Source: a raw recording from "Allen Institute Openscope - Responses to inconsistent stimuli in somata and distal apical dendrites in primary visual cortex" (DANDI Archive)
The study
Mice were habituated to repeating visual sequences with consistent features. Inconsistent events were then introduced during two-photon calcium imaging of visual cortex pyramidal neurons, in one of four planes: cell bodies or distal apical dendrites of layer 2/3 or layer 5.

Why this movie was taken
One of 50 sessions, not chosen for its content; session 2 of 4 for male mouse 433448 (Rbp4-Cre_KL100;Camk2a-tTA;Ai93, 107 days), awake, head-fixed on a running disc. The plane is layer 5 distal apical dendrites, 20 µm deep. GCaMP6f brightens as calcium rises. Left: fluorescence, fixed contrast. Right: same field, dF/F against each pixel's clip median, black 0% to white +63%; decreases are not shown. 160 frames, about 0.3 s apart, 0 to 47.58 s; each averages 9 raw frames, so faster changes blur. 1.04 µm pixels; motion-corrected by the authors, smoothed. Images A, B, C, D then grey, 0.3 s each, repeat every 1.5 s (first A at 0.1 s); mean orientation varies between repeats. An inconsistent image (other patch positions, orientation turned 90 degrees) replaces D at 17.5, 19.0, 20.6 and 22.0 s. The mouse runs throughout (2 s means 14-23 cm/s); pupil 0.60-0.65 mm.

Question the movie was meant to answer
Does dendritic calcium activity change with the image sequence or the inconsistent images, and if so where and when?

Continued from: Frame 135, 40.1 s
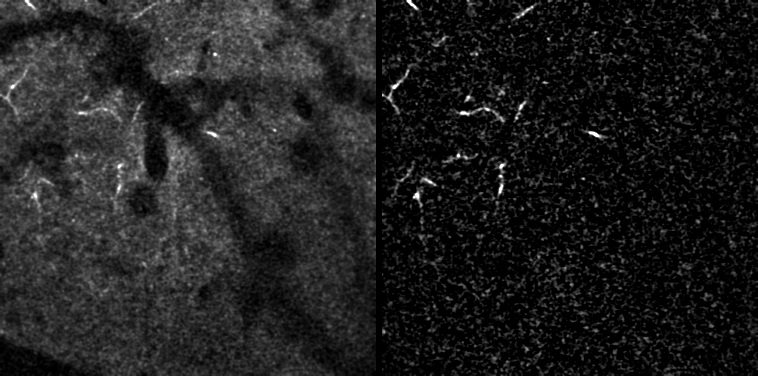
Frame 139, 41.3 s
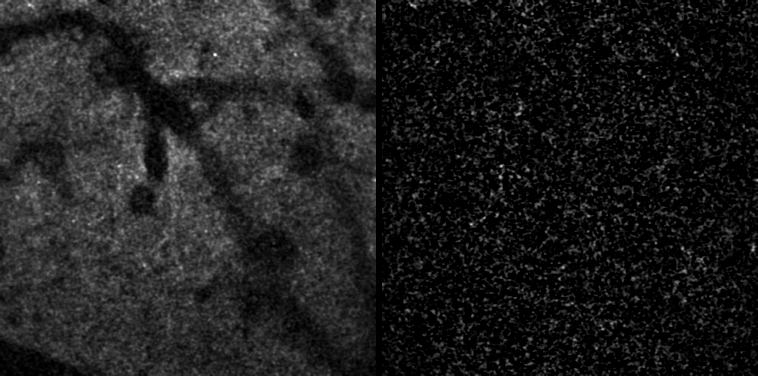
One large set of layer 5 tuft dendrites completes a whole calcium transient as a unit, making this the best-sampled tuft-scale event so far. The fork, curved dendrite, left-hand stubs and beaded segment already elevated in D (40.1 s) brighten together in grey (40.4 s), with calcium now visible far along the fork's upper arm. They peak in A (40.7 s), fall in parallel to about half in B (41.0 s), and leave only faint traces by C (41.3 s). The lengthening need not be a travelling wave, since dendritic spikes spread within milliseconds; thinner stretches probably just cross the detection threshold later.

The shared time course favours a dendritic spike or back-propagating burst in one tuft, or in several co-driven ones, as expected where tuft transients are usually widespread [PMC6974354]. The fork and curved dendrite follow different branches from those of 34.1 s, so this is not that tuft again. The segments that were active alone at 7.2 s do belong to it, so part of the arbor was once visible without the rest. Calcium outlasting D reflects sustained entry and slow clearance, not a response to A, and the steady decline looks like ordinary GCaMP6f decay.

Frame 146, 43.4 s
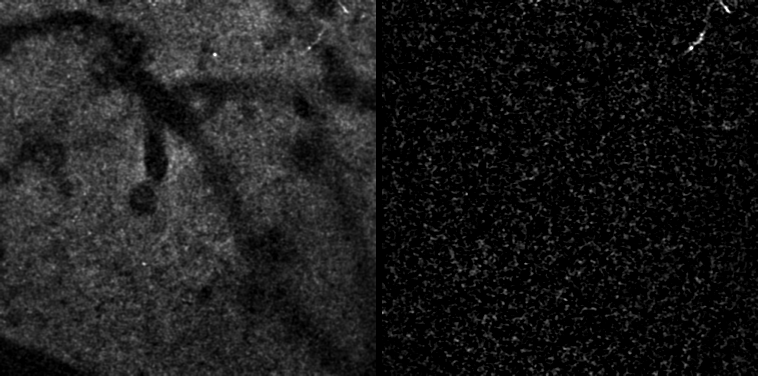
The tuft falls quiet after the 40.1-41.0 s transient, then two separate dendrites become active in turn. The last traces are gone by 41.6 s (D), and grey and B (41.9 and 42.5 s) engage nothing clear, another D without recruitment. By 42.8 s (C) a long, thin process entering from the left edge rises weakly along its length, and by 43.1 s (D) it has dimmed. It is the same dendrite that was lit at 11.4-11.7 and 33.8-34.1 s, each time from C into D. This repeated timing makes it the best single-branch candidate for sequence-linked drive, although most passes leave it silent.

At 43.4 s, around the start of grey, two beaded stretches in the upper-right corner rise strongly within one frame, apparently joined by a faint link. They are probably one dendrite weaving through the plane. The surrounding felt does not brighten, which sets this apart from the diffuse crests in C and favours a local dendritic spike, or a wider tuft event mostly out of view. The drive could have begun late in D, but this single case does not establish it.

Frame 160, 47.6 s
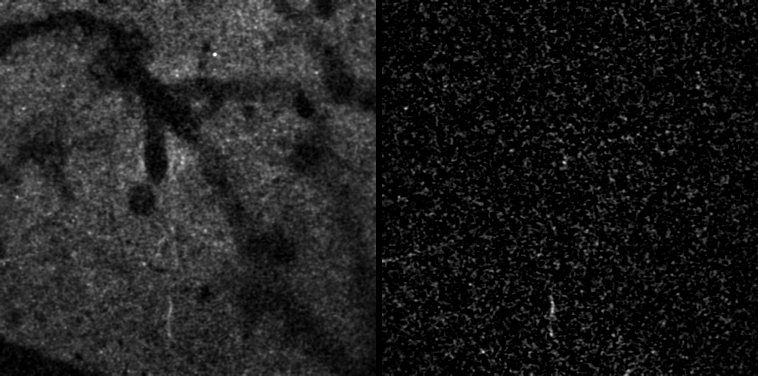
The upper-right dendrite completes a sustained calcium transient, after which the tufts are mostly quiet until one new branch becomes active as the clip ends. Both of its beaded stretches, bright in grey at 43.4 s, remain strong in B (44.0 s), fall to about a third at 44.3 s and are lost by 44.6 s. Their shared plateau and loss support one dendrite or tuft with a spike-driven calcium load, mostly out of view.

From 44.9 to 47.0 s nothing clear is active beyond a faint return of the left-edge process at 45.5 s. At 47.6 s, just into D, a thin segment low in the centre brightens and the left-edge process rises faintly.

Overall, two kinds of signal coexist. Bright dendrites are sparse, with occasional tuft-scale bursts that only loosely favour C and D. The surrounding felt follows the sequence closely, cresting in C in 27 of 32 passes at about 4% above its low in grey and A. It was also unusually high in the grey after three of the four inconsistent images, which suggests a diffuse response to them, but one block of four cannot prove it.

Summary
Layer 5 pyramidal neurons send apical tufts into this outermost cortical layer, where, from other work, feedback meets thalamic and neuromodulatory input. GCaMP6f reports their calcium, which synaptic input, dendritic spikes or back-propagating action potentials could raise. Two signals coexist. The unresolved felt of fine processes rises and falls with the sequence, cresting in C in 27 of 32 passes, about 4% above its low in grey and A. Resolved dendrites are sparse: most stay near baseline, while isolated segments flicker. Scattered groups lit together around 2.4, 9.9 and 14.4 s, and a diagonal dendrite at 14.7 and 15.9-16.2 s. Larger, branched events followed at 18.9-19.2 s (lower left), 20.9-21.5 s (right), 23.3-23.6 s (upper left), 32.6-33.5 s (lower right), 34.1 s (left), 39.2 s (right) and 40.1-41.0 s (left). Rises spanning branch points suggest dendritic spikes or back-propagating bursts in one tuft or several overlapping ones. They decayed with a half-time of about 0.2 s (0.12-0.6 s), compatible with GCaMP6f, and the vessels held their outlines during the sudden losses, so focus shifts are not needed to explain them.

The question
Yes for the diffuse signal, only weakly for single dendrites. The felt locks to the 1.5 s sequence throughout, cresting about 0.8 s after A onset. In layer 2/3 of this area, too, neuropil responds more reliably than neighbouring cells [PMC5519560]. The locking is absent from this mouse's next session and from two other mice, so it is not general. About nine of thirteen separable dendritic events began in C or D, where five would be expected, yet many C and D images were silent and strong recruitment occurred in A (39.2 s).

After the inconsistent images, the grey-period felt was raised at 18.0, 19.5 and 20.9 s (about +1, +5 and +2%, against -1.5% elsewhere) but not at 22.4 s. A larger rise at 24.5-24.8 s had no mismatch. In this mouse's next session the felt rose 0.3-0.6 s after all four inconsistent images, so a diffuse response is likely in this animal; three trials in one other mouse showed none. It could reflect the new patch positions and orientation rather than violated expectation. Single dendrites gave no consistent response: the 18.9 s burst began before the second mismatch.

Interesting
1. The felt rises after most inconsistent images, while bright dendrites do not follow consistently. Many thin processes may share a weak mismatch input, or the new patches may fall in this region's receptive field. Confidence is moderate for a response and low for prediction error. Show the same inconsistent image as an expected one, and compare across the session.

2. One left-edge process was active at 11.4-11.7, 33.8-34.1 and 42.8-43.1 s, each time from C into D. This neuron may prefer late images or receive a shared sequence input. By contrast, the upper-left forks at 23.6, 34.1 and 40.1 s are three different dendrites. Confidence is high for recurrence and low to moderate for tuning. Compare its events with shuffled image times over the session.

3. Segments active alone at 7.2 s lit again at 40.1-41.0 s as part of a much wider event. This may separate local or weak calcium from a tuft-wide spike; in sparsely labelled layer 5 tufts only about 3% of events were branch-specific [PMC6974354]. Confidence is moderate for shared sites and low for local origin, because overlapping tufts or a subthreshold rise elsewhere could mimic it. Image sparsely labelled tufts in fast volumes together with their somata, and block NMDA receptors locally.

